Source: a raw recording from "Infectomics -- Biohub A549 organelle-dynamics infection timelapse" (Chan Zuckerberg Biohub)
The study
Live A549 human lung adenocarcinoma cells carrying fluorescent reporters were filmed over time on Mantis, a combined label-free and light-sheet microscope, as uninfected controls (well B2), with dengue virus at MOI 5 (B3) or with Zika virus at MOI 5 (B4); 81 fields per condition. The collection was made to record organelle and cell dynamics during infection.

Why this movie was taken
It is one of the 81 Zika fields in well B4, not chosen for what it shows, and may be uneventful. Left: fluorescence, green = CAAX-mScarlet (plasma membrane), magenta = H2B-IFP (nucleus). Right: label-free phase of the same field. No channel reports which cells are infected. 11 frames, 120 min apart, 5 to 25 h after infection (taking the archive's hours post perturbation as the first frame); 0.260 µm per pixel. Fluorescence is a projection that may not span the cells' whole depth, whereas phase is one plane, so the panels need not match. Gamma is 0.7, contrast is fixed and the brightest parts can saturate. Bleaching, drift and focus are uncorrected. Fields of one well can overlap, so they are not independent replicates.

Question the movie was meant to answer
Do the shape, membrane, nuclei, number or behaviour of A549 cells change between 5 and 25 h after Zika virus is added, and if so how and when, compared with uninfected and dengue fields?

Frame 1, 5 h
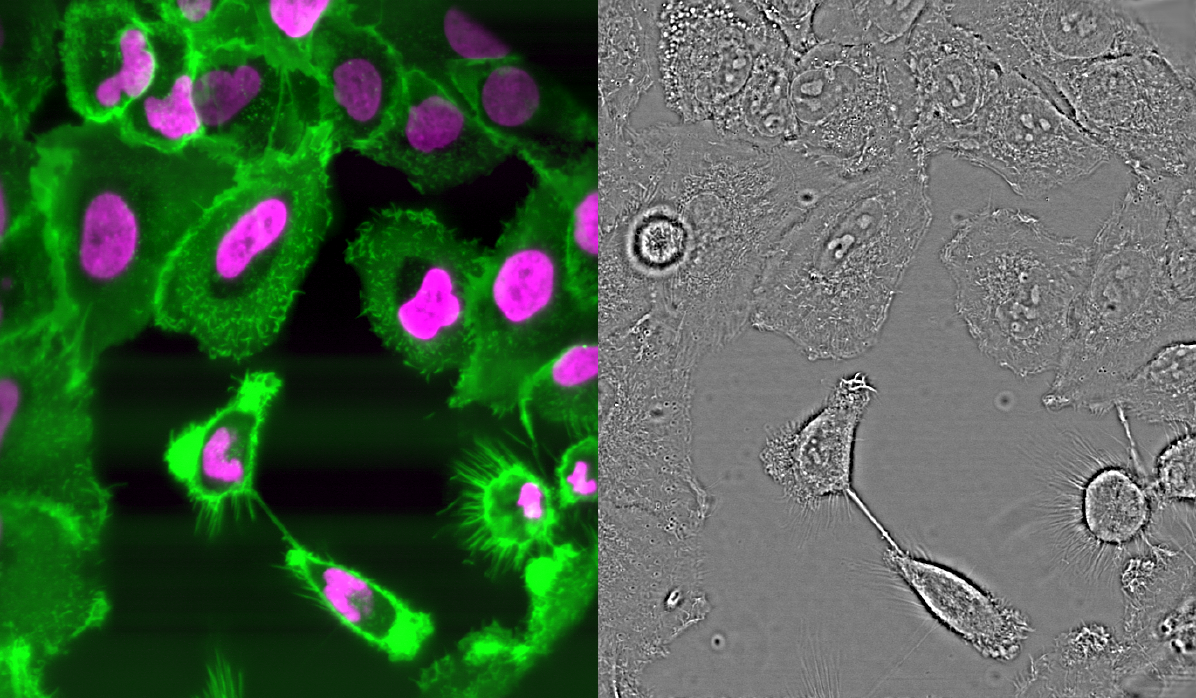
These are A549 cells, a lung adenocarcinoma line that grows as a flat, loosely joined epithelial sheet, spreading and dividing into free space. Lipid-anchored CAAX-mScarlet marks the plasma membrane and H2B-IFP the chromatin, while phase adds nucleoli and cytoplasmic granules. In other work, Zika enters by endocytosis, releases its RNA from acidified endosomes and replicates on remodelled ER. At 5 h it would probably be at early translation and replication, before most progeny release. The experiment asks whether that hidden programme later alters cell shape, membrane, nuclei or number; nothing here shows which cells are infected.

The culture looks healthy and proliferative. Most cells are well spread around an open gap, with smooth nuclei, clear nucleoli and short membrane projections on their surfaces. In the gap, two compact cells joined by a thin strand are probably daughters finishing division: both have small, indented nuclei, as in early G1, and bright, ruffled outer ends that suggest they are crawling apart. A tether between unrelated cells remains possible. Near the gap's edge, a rounded cell with a small, compact nucleus is fringed by fine fibres, probably retraction fibres left by mitotic rounding; its small-nucleus neighbour may be its sister. Rounding from stress is an alternative, and respreading would argue against it.

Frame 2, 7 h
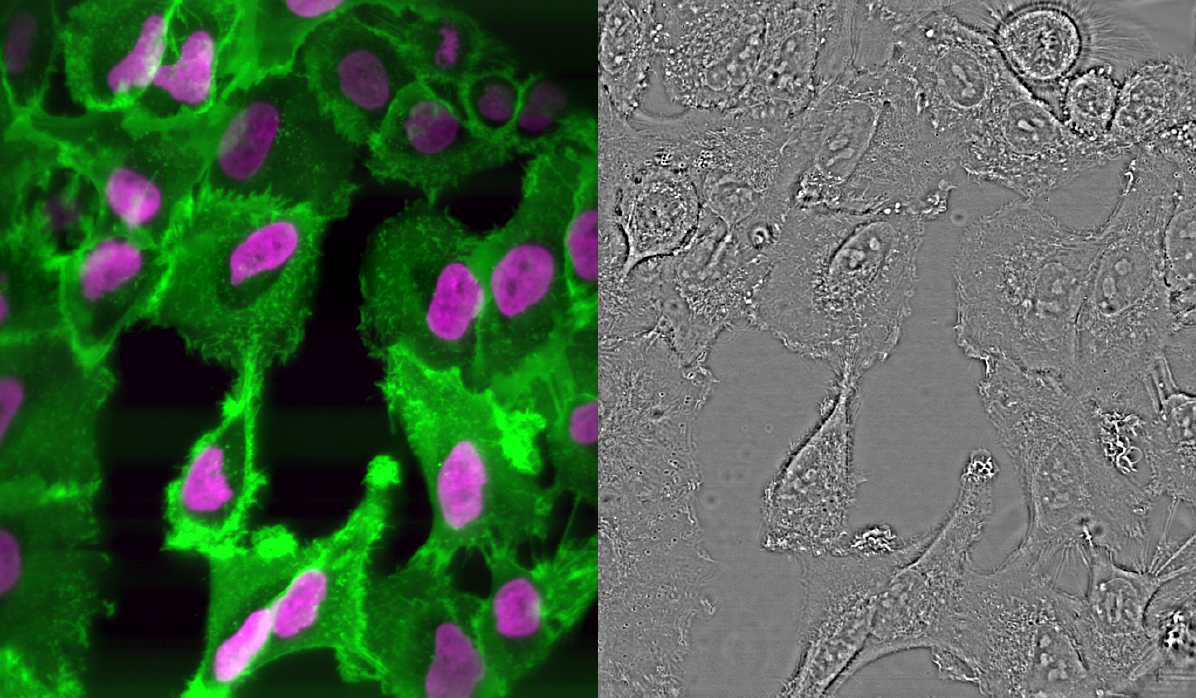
The culture is still cycling and closing its gap, with no visible sign of virus damage. Beside the gap, a well-spread cell with a larger, smooth oval nucleus now occupies the rounded cell's place. If it is the same cell, this fits reattachment and chromatin decondensation after mitosis and weakens the stress reading.

The strand between the two compact cells has gone, as expected if it was a cytokinetic bridge that broke or underwent abscission. The upper cell has stretched to touch the sheet. The lower one probably joined the pair with overlapping nuclei, though two hours is too long to trace it securely.

New divisions are likely. In the upper sheet, a round, fibre-fringed cell holds a narrow chromatin bar, probably a metaphase plate, next to two small rounded cells that could be recent daughters. On the other side, two smaller nuclei have replaced one large nucleus, suggesting division, although migration could do the same. Any Zika replication under way has not visibly blocked mitotic entry in this field.

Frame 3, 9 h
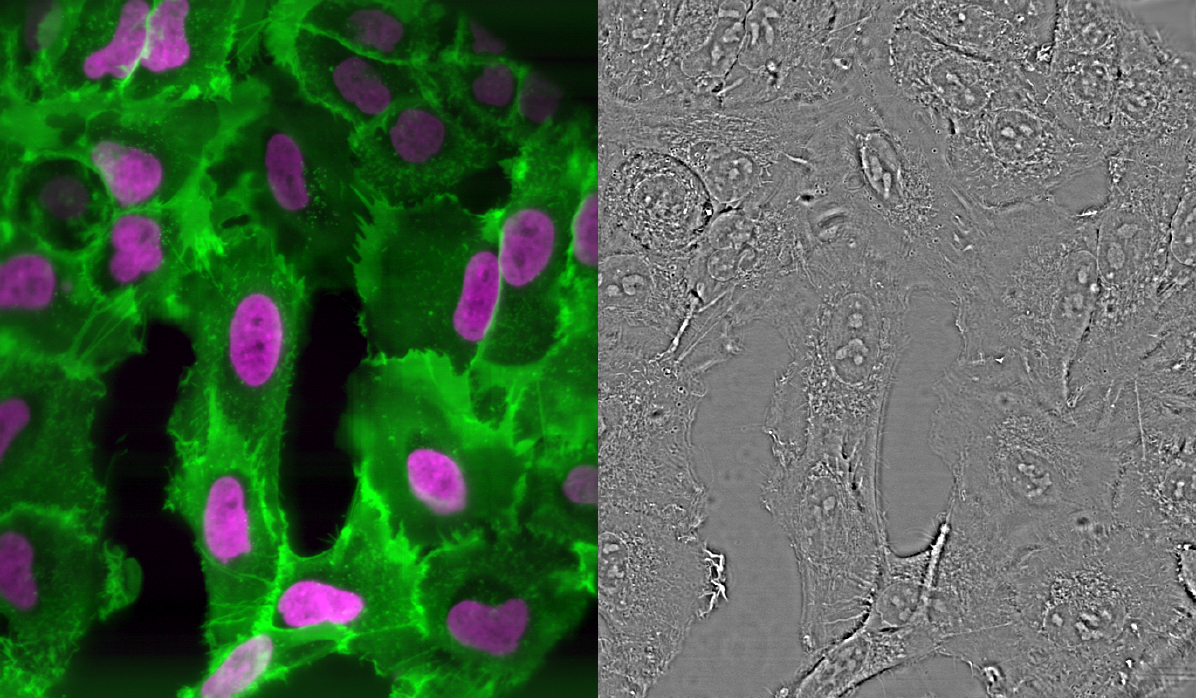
The sheet is closing its gap mainly by migration and spreading. The large cell above the gap has probably moved down and lengthened, while the compact cell it touched has flattened and stretched. Their narrow contact is now a broad column of two cells that splits the gap in two. Thin lamellae have sealed most of the gap's upper end. The thick, ruffled membrane tips seen at 7 h are gone, probably flattened into protrusions as actin-driven spreading and adhesion took over. Below the column, a smooth concave edge suggests contractile tension between attached cells.

The probable metaphase cell is no longer round, and flat cells with nucleoli occupy that area. This fits mitotic exit and respreading, although individual daughters cannot be traced securely.

One granular, rounded cell in the left sheet has persisted since 7 h with a dim, round nucleus and no visible condensed chromosomes. It may be stressed or lying above its neighbours; nothing ties it to Zika.

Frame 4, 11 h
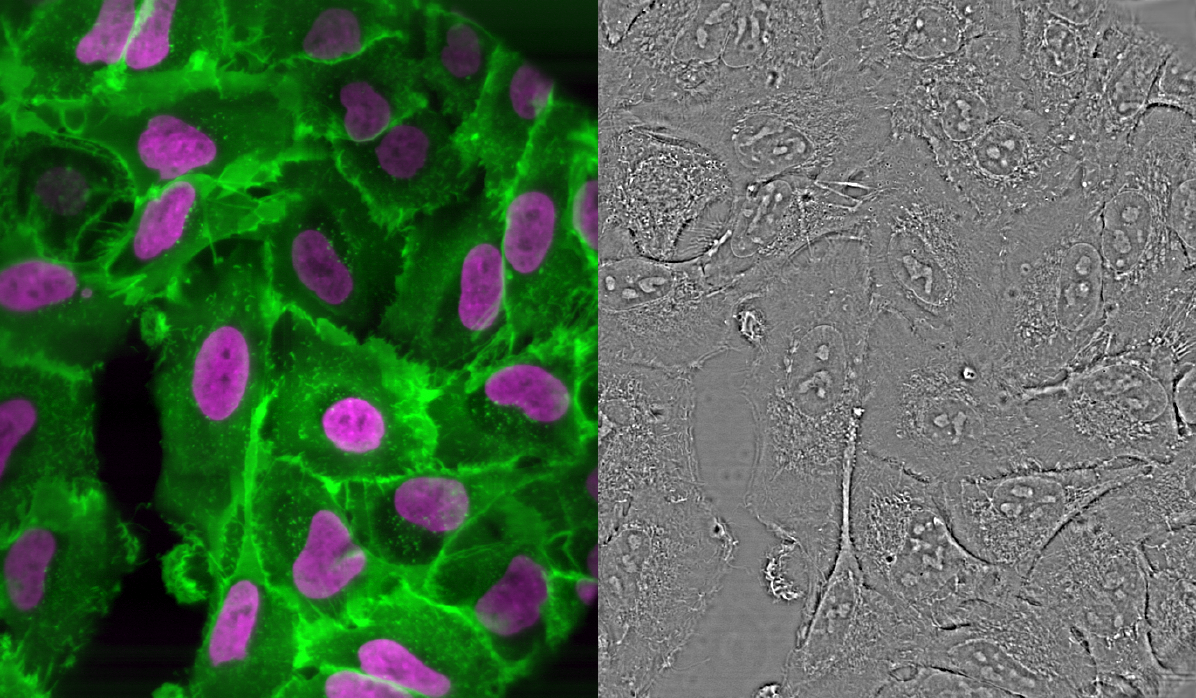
The sheet has sealed the arm of the gap beside the two-cell column, again mainly by migration. The cell on the column's far side has probably crossed the space, since its nucleus has shifted toward the column and its membrane now meets the upper column cell. Its thick, ruffled membrane on the opposite side may be a rear being pulled in, or overlap with its neighbour.

The lower column cell appears to have crawled away from its partner. Its nucleus lies farther down, and a long, tapered process runs back along the new seam, probably a trailing tail whose adhesions have not yet released. The remaining gap is narrower, and curled membrane folds at its edges suggest ruffling or partial retraction of protrusions.

The two nuclei that replaced one large nucleus in the left sheet by 7 h are joined by a thin H2B thread. It is probably a chromatin bridge, which supports their origin as sisters and suggests that some chromosomes did not separate cleanly.

No clear mitotic figure is visible. The granular cell still has its dim, round nucleus after about four hours, making ordinary mitosis unlikely. Elsewhere the cells remain spread, with clear nucleoli and no field-wide damage.

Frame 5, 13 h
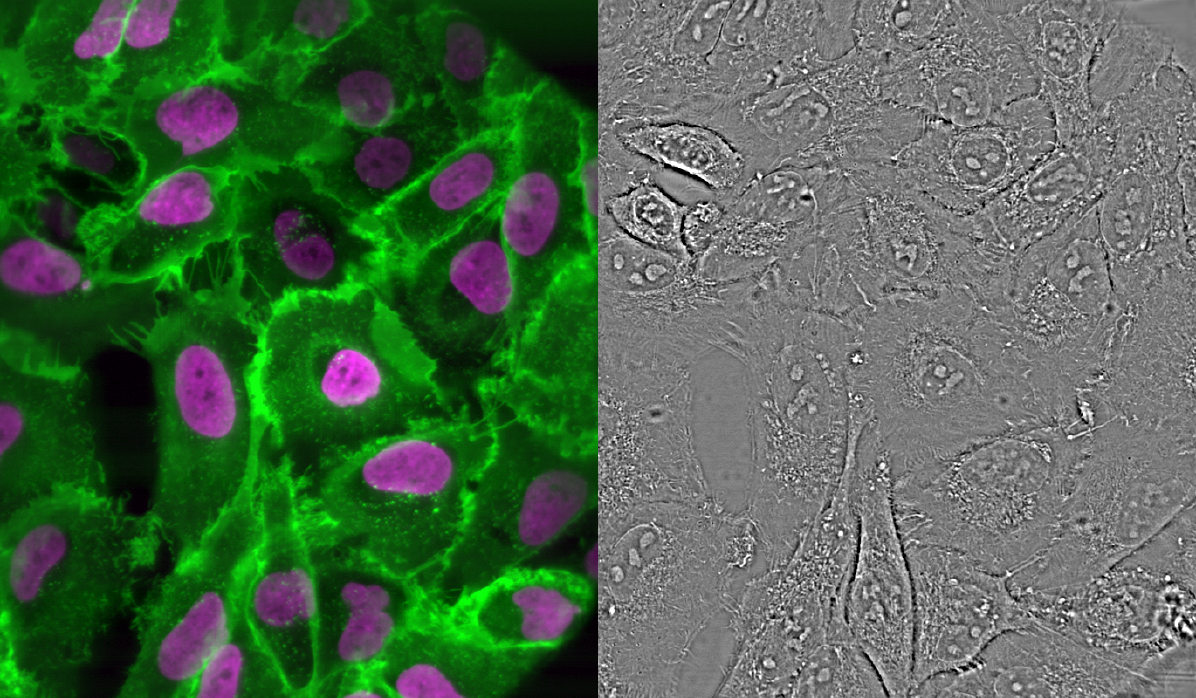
The granular cell in the left sheet has probably divided. In its place lie two compact cells with thick, refractile edges, and both nuclei are as dim in H2B as the one before, as expected if daughters inherited a low-expressing parent's chromatin. No mitotic figure was caught, so a neighbour arriving is possible.

Migration is still closing the gap, and membrane from its two sides now meets near the lower end, leaving a smaller opening. The upper column cell stays attached to the cell above by taut strands, probably retraction fibres as they separate. Its partner across the seam has moved up and spread a flat lamella over or under its neighbour, while a spindle-shaped cell has wedged in below.

A flat cell with dim H2B above that partner has indented its nucleus, with CAAX puncta gathered at the notch, and its projected nuclear area has fallen from about 210 to 170 µm². Organelles may be pressing on the nucleus; nothing shows that the cell is infected. The two sister nuclei in the left sheet still share a thin H2B thread.

At the lower edge, one cell has contracted into a thick, granular body. Stress, early death and premitotic rounding all remain possible; none can be assigned to Zika.

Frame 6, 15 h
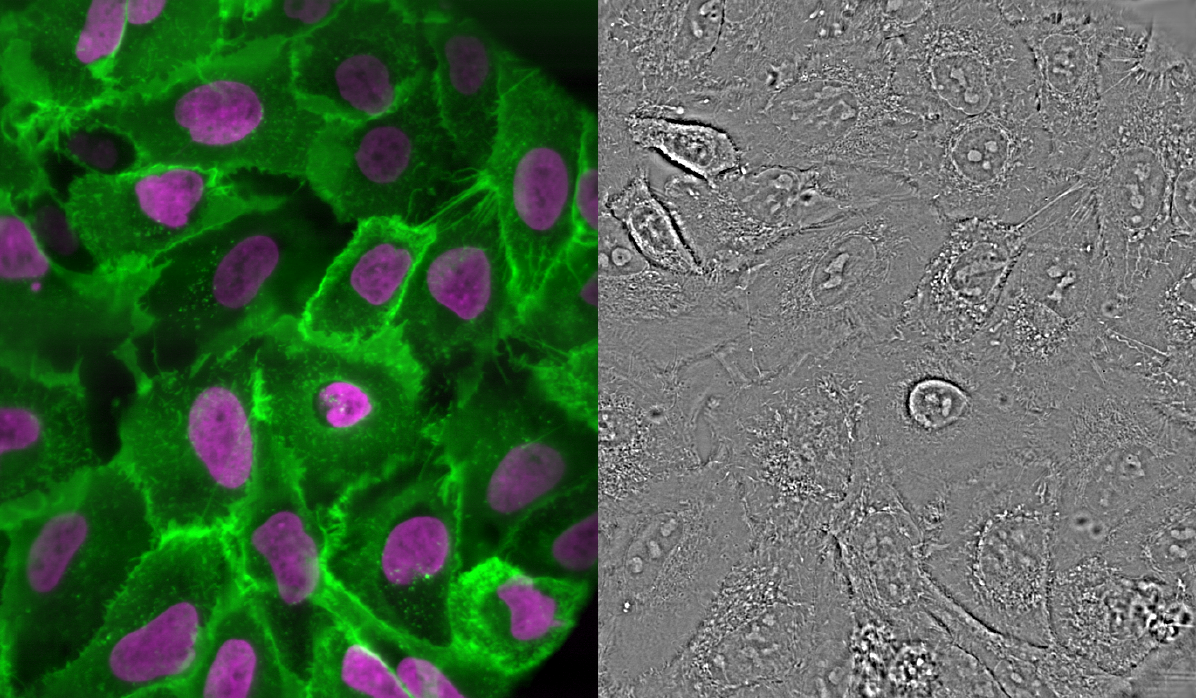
The bright-nucleus cell across the seam from the upper column cell has drawn in its nucleus while the rest of it stays flat and attached. The nuclear outline has shrunk from about 170 to 115 µm² to a kidney shape with CAAX-labelled puncta in its notch, and phase shows a sharp refractile rim enclosing both nucleus and notch. H2B per unit area has not risen, so the chromatin is probably not condensing; part of the nucleus may instead be pushed out of the projected depth. The surrounding cytoplasm has lost most of its granules, so organelles have probably drawn in around the nucleus. In other work, Zika's ER-derived compartment sits beside the nucleus and bends it into a bean shape (PMC8699624), so this could be an infection effect. However, an uninfected cell in this experiment shows the same rim and notch, so a passing stress is at least as likely. Mitosis is unlikely in a flat cell with a notched nucleus.

The dimmer flat cell indented at 13 h again has a smooth oval nucleus, so such bending can reverse. Neighbouring cells are still migrating and narrowing the gap; the upper column cell's taut strands have gone, probably released. The granular cell at the lower edge stays contracted with one indented nucleus, which weakens the premitotic reading. A second coarse granular clump near the bottom may be remains of a dying cell.

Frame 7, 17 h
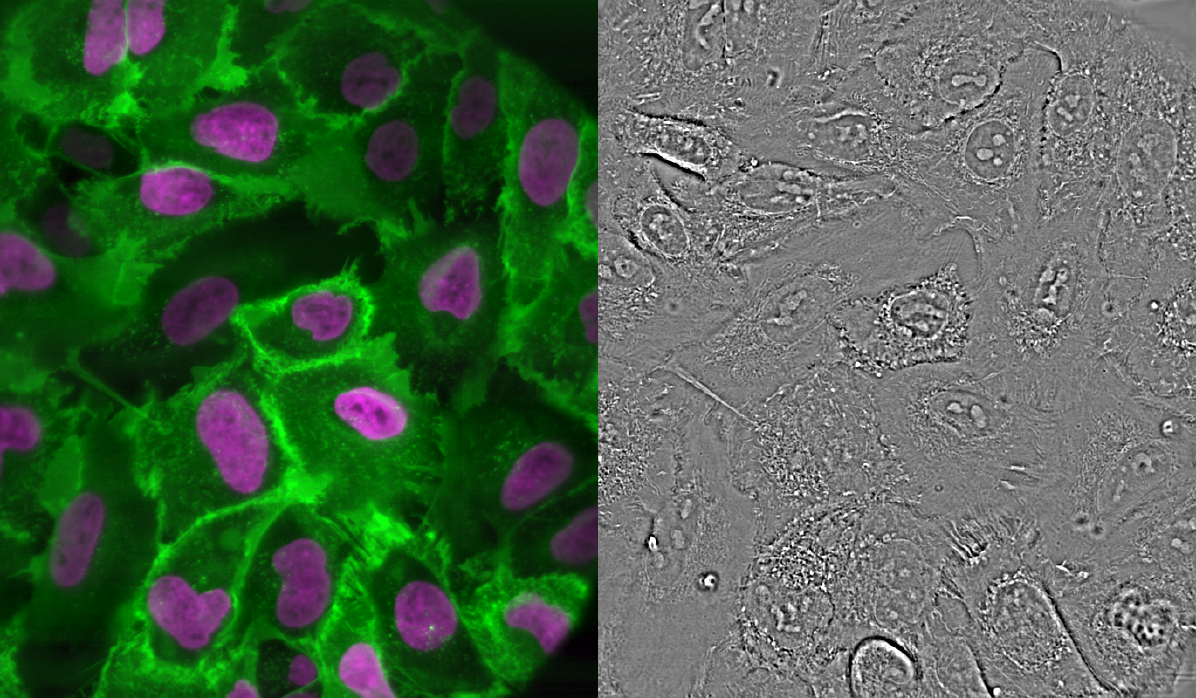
The cell that had drawn in its nucleus has reversed the change, which argues against early death. Its nucleus is again a broad oval of about 185 µm² with two clear nucleoli, most of its H2B signal is back in view, the refractile rim is gone, and the cell remains flat and attached. A passing contractile or osmotic stress could explain this. A few CAAX puncta remain over the nucleus.

Other nuclei are now bending, although the upper column cell keeps a large, smooth oval one. Above the recovered cell, a granular neighbour has drawn in to a compact body with a notched nucleus, and the cell to its right has a nucleus that is concave where granules gather. Below the column cell, one nucleus is curved, and the lower-left cell's nucleus looks lobed below a coarse granular cluster. Organelles crowding beside the nucleus probably press on it, as Zika's ER-derived compartment can in other work. However, another notched nucleus has smoothed since 15 h, so migration or contraction could also explain these shapes.

A rounded, refractile cell with weak H2B has appeared where the granular clump lay; its fate is unclear.

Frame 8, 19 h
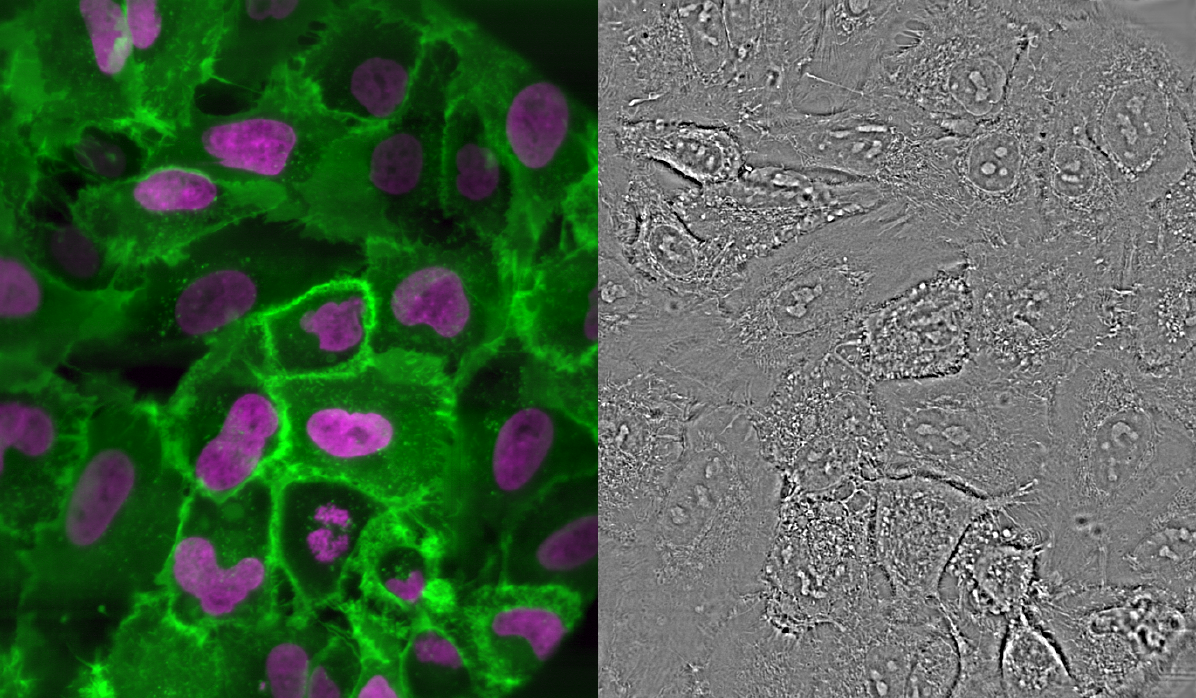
Several neighbouring cells below the old gap are now contracting and deforming their nuclei, which fits the reading that something presses from the cytoplasm. The lower-left cell's nucleus has deepened from lobed to a U shape. Above it, the upper column cell's nucleus, a smooth oval until now, has become waisted, and the compact granular cell is more sharply indented, its border drawn taut. In other work, Zika's juxtanuclear ER-derived compartments bend nuclei and become common between 12 and 24 h (PMC8699624), so infection is a good candidate, though contraction and crowding could contribute and uninfected cells can also bend their nuclei.

The cell beside the lower-left one, whose nucleus was curved at 17 h, has probably condensed its chromatin into two ragged clumps, with CAAX puncta around and between them. This could be prometaphase or disordered mitosis, but the cell remains angular rather than round, so early death is also possible.

Next to it, a cell has drawn in to a refractile, granular body with a crescent of nucleus beside a puncta-containing cavity and bulging membrane. Only about a fifth of its earlier H2B is in view, so much of the nucleus may lie outside the projected depth. Severe stress is likely, and early death is possible. Most cells elsewhere remain spread, with clear nucleoli.

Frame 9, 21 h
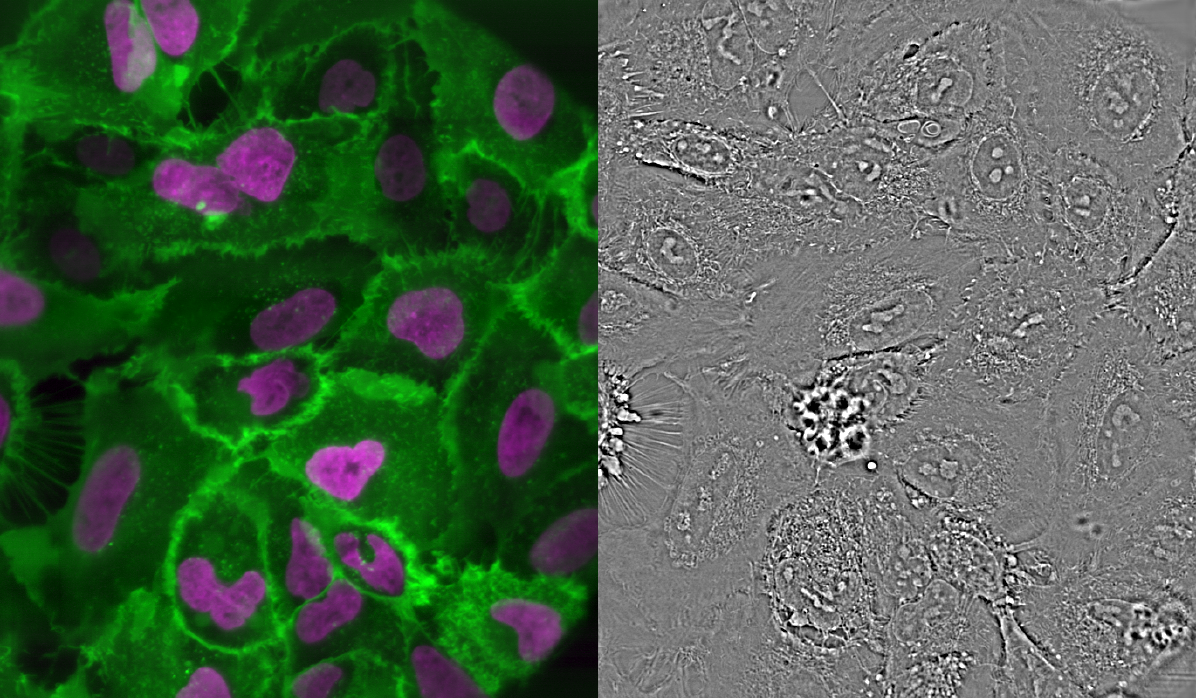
Nuclear deformation is persisting or spreading in the cells below the old gap, and the upper column cell has probably died. Where its waisted nucleus lay, H2B is gone and phase shows a cluster of refractile blebs, as in apoptosis with the remains above the fluorescence projection; debris settling over a displaced cell is possible. The compact granular cell now lies beside the blebs, with a folded nucleus. The lower-left cell has rounded its border and thickened into a granular body around its still U-shaped nucleus, with CAAX puncta in the notch. At the left edge, another cell has contracted, leaving radiating retraction fibres, through either stress or mitotic rounding.

Two smooth, small, adjacent nuclei replace the ragged chromatin clumps and together hold roughly the parent's earlier H2B, favouring completed mitosis over death. Beside them, the contracted cell's nucleus has come back into view, with about 70% of its 17 h H2B, and wraps around the puncta-filled cavity, so the cell has partly recovered. CAAX puncta suggest crowded endomembranes, but do not identify Zika's ER compartments.

In the upper sheet, the two sister nuclei have slid together and now touch, beside large CAAX spots. Most cells elsewhere remain spread.

